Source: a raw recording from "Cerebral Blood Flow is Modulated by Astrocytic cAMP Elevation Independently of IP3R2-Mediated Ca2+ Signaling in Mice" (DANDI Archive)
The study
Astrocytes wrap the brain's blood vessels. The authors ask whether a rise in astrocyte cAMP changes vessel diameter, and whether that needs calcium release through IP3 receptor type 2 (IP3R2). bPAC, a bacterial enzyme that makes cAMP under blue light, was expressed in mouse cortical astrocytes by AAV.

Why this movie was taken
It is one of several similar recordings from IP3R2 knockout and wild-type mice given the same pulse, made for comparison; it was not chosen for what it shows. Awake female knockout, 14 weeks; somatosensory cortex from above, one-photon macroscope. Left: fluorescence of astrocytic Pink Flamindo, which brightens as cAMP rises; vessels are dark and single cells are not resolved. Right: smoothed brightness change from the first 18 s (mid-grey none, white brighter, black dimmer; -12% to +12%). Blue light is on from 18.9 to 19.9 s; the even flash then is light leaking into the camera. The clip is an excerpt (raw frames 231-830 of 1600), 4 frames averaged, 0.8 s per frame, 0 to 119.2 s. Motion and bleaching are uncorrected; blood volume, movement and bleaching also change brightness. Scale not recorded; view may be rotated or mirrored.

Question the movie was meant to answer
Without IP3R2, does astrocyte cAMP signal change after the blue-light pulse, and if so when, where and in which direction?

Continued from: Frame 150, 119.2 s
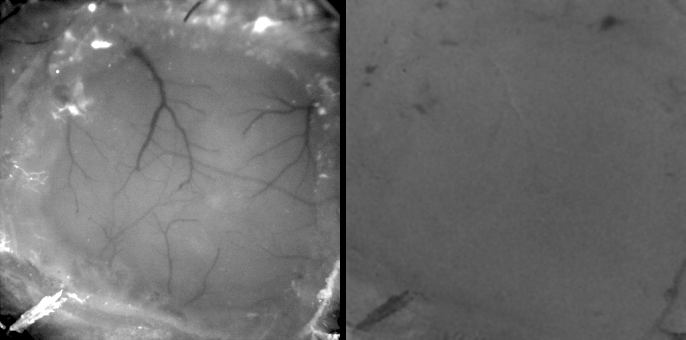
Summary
Astrocytes wrap cortical vessels, and their cAMP reflects the balance between cyclases and phosphodiesterases. Here bPAC supplied an extra, light-driven source. Before the pulse, brightness swung by about 1% in vessels and tissue (about 1.6 to 6.4 s), probably from blood volume and brain movement, with no sustained cAMP change. The flash at 19.2 s was leaked light. Once it ended, Pink Flamindo over central cortex stood about 8% above baseline at 20.8 s and reached about 10% by 24.8 s, as expected if bPAC, or the sensor's response, outlasts the pulse. The signal stayed near a plateau to about 36 s. It then dimmed, at first mostly in step with the whole field; from about 46 s the central patch also lost its excess over outer cortex, as local phosphodiesterase breakdown would predict. That excess was halved by about 63 s and nearly gone by about 90 s. The hot spot held its contrast until about 54 s and lost half by about 76 s. Brief vessel episodes recurred throughout (for example near 4, 36, 49, 73, 88, 91, 104 and 116 s) without following this slow course, and much of the brightness change in them was shared by the window margin. Cortex ended about 3% below baseline, probably from bleaching, blood volume or position.

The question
Yes: without IP3R2, the astrocyte cAMP signal very probably rose after the pulse. The increase was broad but strongest in central cortex, with one fixed hot spot, and weaker around the large branching vessel. It was clear by 20.8 s, held until about 36 s and had mostly gone by 95 s. The movie answers direction, timing and place clearly for this animal. The central excess that remains with the light off (20.8 to 45.6 s), unchanged through the field-wide step at 36.0 s, and its loss from about 46 to 90 s show it best. Amount is answered only partly, because bleaching, blood and movement are uncorrected and no sensor-only control is included. In companion recordings, another from this mouse, two from other knockouts and two from wild-type mice also rose and fell halfway back by roughly 57 to 62 s, so no dependence on IP3R2 is obvious; so few uncorrected recordings cannot exclude one. The movie cannot say whether calcium or vessel diameter changed.

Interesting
The hot spot appeared by 20.0 s, never visibly spread, and outlasted the patch around it. It recurs at the same place in the second recording from this mouse, so it is a fixed feature of the tissue, perhaps a cluster of astrocytes with more bPAC or sensor, with cAMP staying largely local despite possible gap junctions. I am confident it stays put, but not of the cause, since scattered light hides fine spread. Expression maps, two-photon imaging and gap-junction block would test this.

A one-second pulse left excess signal for over a minute. In neurons, a current driven by bPAC-made cAMP halves in about 10 s after a 50 ms flash (PMC8522238). Slow phosphodiesterase clearance in astrocytes, lingering bPAC activity after a longer pulse or slow sensor unbinding could each set the longer time here. The duration is fairly secure; the cause is not. Phosphodiesterase inhibitors, graded pulses and sensor calibration, with a sensor-only control, would separate them.

The vessels and tissue changed brightness together in irregular episodes, including before the pulse. Arousal-linked blood flow, vasomotion or brain motion could cause this; I am confident of the recurrence, less so of the source. Pupil and movement tracking, motion correction, haemoglobin reflectance and direct diameter measurement would test it.

